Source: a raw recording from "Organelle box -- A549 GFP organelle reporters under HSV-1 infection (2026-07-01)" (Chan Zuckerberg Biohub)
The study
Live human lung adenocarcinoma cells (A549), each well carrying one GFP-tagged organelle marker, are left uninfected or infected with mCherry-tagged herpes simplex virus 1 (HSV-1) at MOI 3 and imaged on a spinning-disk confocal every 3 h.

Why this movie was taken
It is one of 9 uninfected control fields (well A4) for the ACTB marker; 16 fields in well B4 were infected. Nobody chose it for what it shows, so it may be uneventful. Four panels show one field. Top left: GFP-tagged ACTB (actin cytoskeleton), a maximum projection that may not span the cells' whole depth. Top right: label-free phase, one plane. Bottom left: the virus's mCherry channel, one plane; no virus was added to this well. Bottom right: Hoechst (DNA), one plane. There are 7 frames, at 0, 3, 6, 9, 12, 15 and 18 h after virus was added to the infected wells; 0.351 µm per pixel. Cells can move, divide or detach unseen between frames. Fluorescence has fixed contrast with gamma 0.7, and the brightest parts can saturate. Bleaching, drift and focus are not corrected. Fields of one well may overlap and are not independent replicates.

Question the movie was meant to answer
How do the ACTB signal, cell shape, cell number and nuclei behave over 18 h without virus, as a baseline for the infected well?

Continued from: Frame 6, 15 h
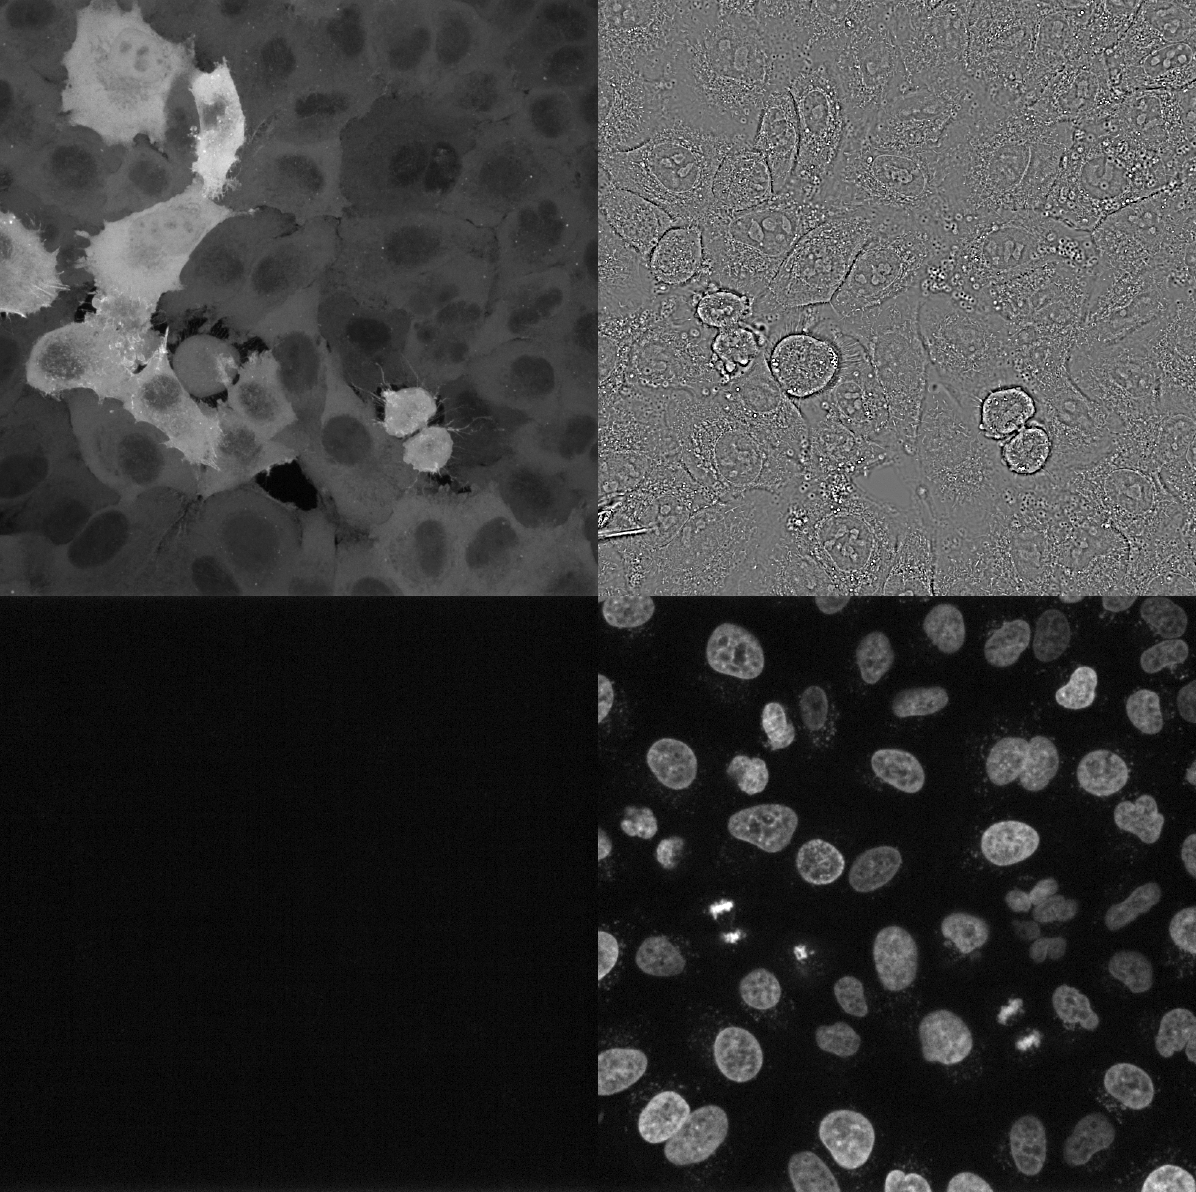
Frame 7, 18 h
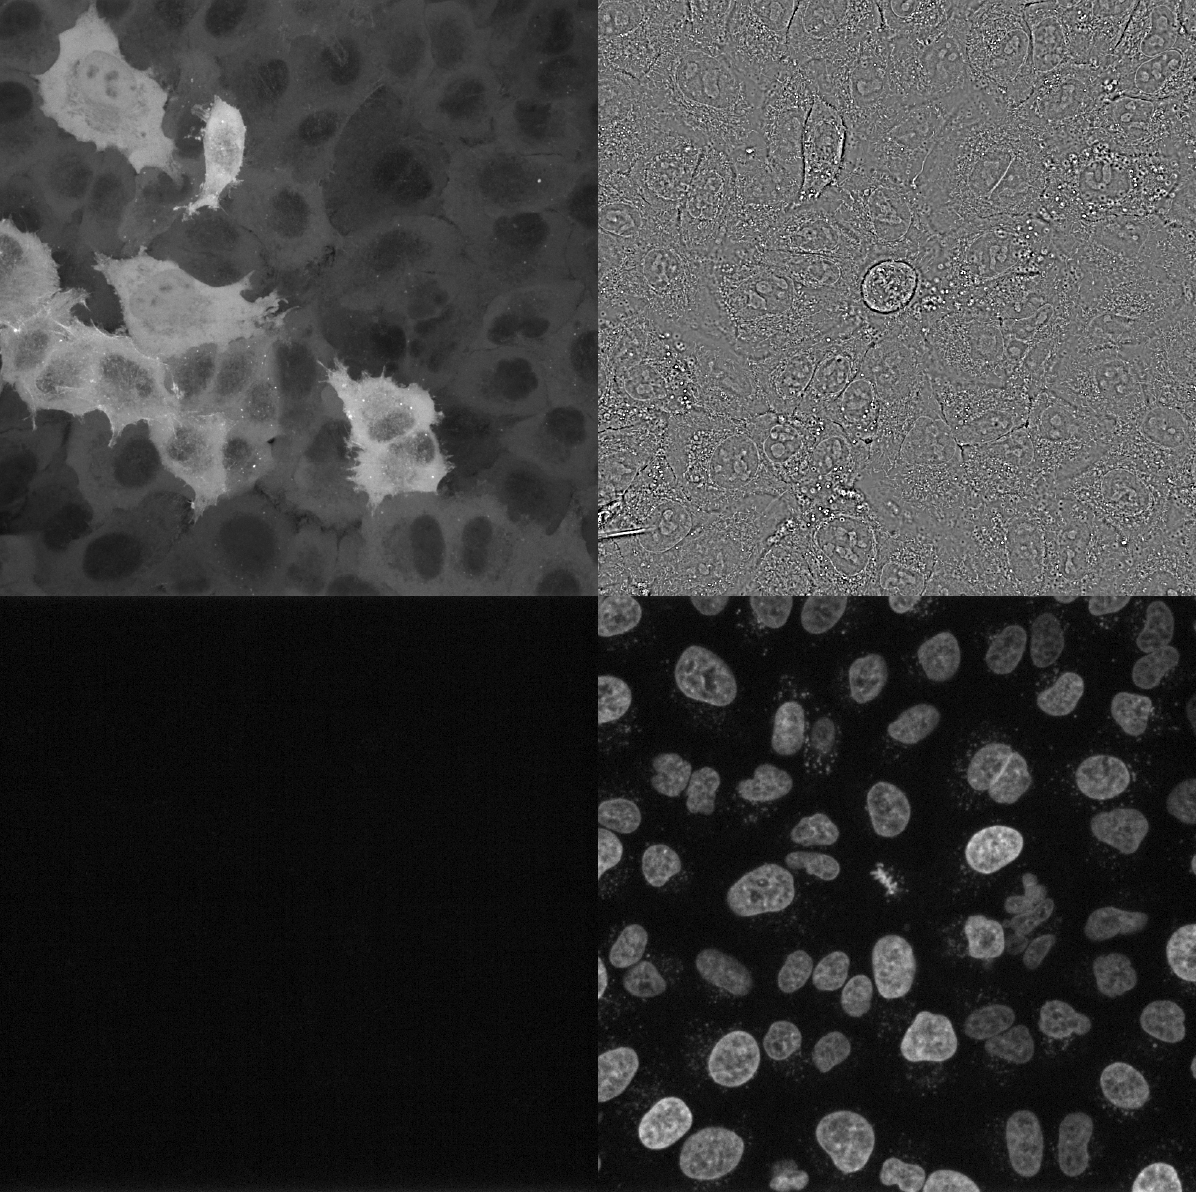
The A549 cells complete the divisions begun at 15 h and the sheet closes over nearly all open substrate. The late-anaphase pair has become two flat, spiky, ACTB-rich daughters with decondensed nuclei, so rounding reversed within 3 h as adhesions and protrusions presumably reformed. No condensed chromosomes remain where the hooked-nucleus cell and neighbouring sphere stood. Pairs of small nuclei in the ACTB-rich group are probably their daughters, though lineages are ambiguous. Above it, the speckled nucleus has given way to two narrow nuclei, while the nucleus beside it has probably become the irregular chromosome plate in a newly rounded cell, fitting prometaphase or metaphase.

The lower gap has closed. About 70 nuclei are visible, counting those at the field edge, nearly twice the starting number, through division and probably some migration. The multinucleate cluster persists, more crumpled. The large dim cell still holds two nuclei pressed along a bright seam, as it has since 0 h, so this is a stable binucleate state that went without a visible division while its neighbours divided. With mCherry dark, the baseline is motility, proliferation and transient rounding, with no sustained ACTB collapse.

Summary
A549 cells use one actin system to spread, crawl, adhere and divide. At 0 h, flat islands holding just under 40 nuclei, none of them mitotic, were separated by bare substrate over about 28% of the field. GFP-ACTB filled their cytoplasm and marked edge cables, spikes and ruffles. By 6 h, crawling and spreading had merged the central islands, with ruffles pushing out where a smooth cable had held the edge.

From 9 h, mitosis became visible. Cells rounded up on retraction fibres, one with a metaphase bar and one with a three-armed, probably multipolar chromosome figure. By 12 h the first had left two respread daughters, while the second left a cluster of small nuclei, probably through failed cytokinesis; another pair was in late anaphase or telophase. At 15 h, two cells had separated chromosomes and a third was rounded. By 18 h these had probably respread as daughters, one new mitotic cell had appeared, and the sheet was closed. About 70 nuclei were then in view, from division plus some likely migration. Migration and division together thus filled the space, with rounding only transient.

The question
This movie answers the question clearly in kind, but only partly in number. ACTB stays mainly cytoplasmic and edge-enriched, with large, persistent differences between cells and no sustained collapse (0–18 h). Typical cell brightness falls only about 10%, while the brightest cell fades by at least a quarter from a partly saturated start. Shape shifts from loose islands to a continuous sheet (open substrate 28%, 14%, 1.5% and about 0% at 0, 6, 12 and 18 h), interrupted by mitotic rounding at 9, 12, 15 and 18 h; cells rounded at 9, 12 and 15 h had flattened by the next frame. Nuclei nearly double in number, and small paired, lobed, clustered or double nuclei occur without virus. mCherry stays dark.

Hoechst brightness falls by more than half even in nuclei that do not divide, probably from bleaching or dye loss, so a dimming nucleus is not by itself a sign of infection. Two other fields of this well also closed their gaps and lost Hoechst, whereas in one infected field open substrate rose from about 21% to 50% as mCherry appeared.

Rates remain uncertain: 3 h gaps hide divisions, cells cross the field edges, bleaching is uncorrected, and fields of one well are not independent replicates.

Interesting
1. A rounded cell with a three-armed chromosome figure (9 h) was replaced by clustered small nuclei in a flat cell, still present at 18 h. A tripolar spindle followed by failed cytokinesis is likely, a route reported for spontaneous tripolar mitosis in other cells (PMC13325660); slippage is an alternative. I am only moderately sure the cell is the same one and that it is a single cell at the end. Imaging every 5 min with histone, tubulin and membrane markers would tell. A separate large dim cell kept two pressed nuclei from 0 to 18 h without visibly dividing.

2. Two very bright cells show ACTB signal over the nucleus about equal to the surrounding cytoplasm, with dark, nucleolus-like spots (clearest from 9 h), while typical nuclei are distinctly darker than their cytoplasm. This suggests a nucleoplasmic actin pool, perhaps from overexpression. I am moderately sure, since the projection mixes in cytoplasm. Optical sections and a nuclear actin nanobody would test it.

3. The brightest ACTB cell stays motile without visibly dividing. Between 3 and 9 h its nucleus loses about three quarters of its Hoechst signal, well beyond the third or so lost by steady nuclei elsewhere, and puncta lie nearby. The puncta could be dye in lysosomes, mitochondrial DNA or stress-related DNA fragments, and the dimness could be focus. I am unsure of the cause. LysoTracker, a mitochondrial marker, z-stacks and tracking of more high expressers would separate these.

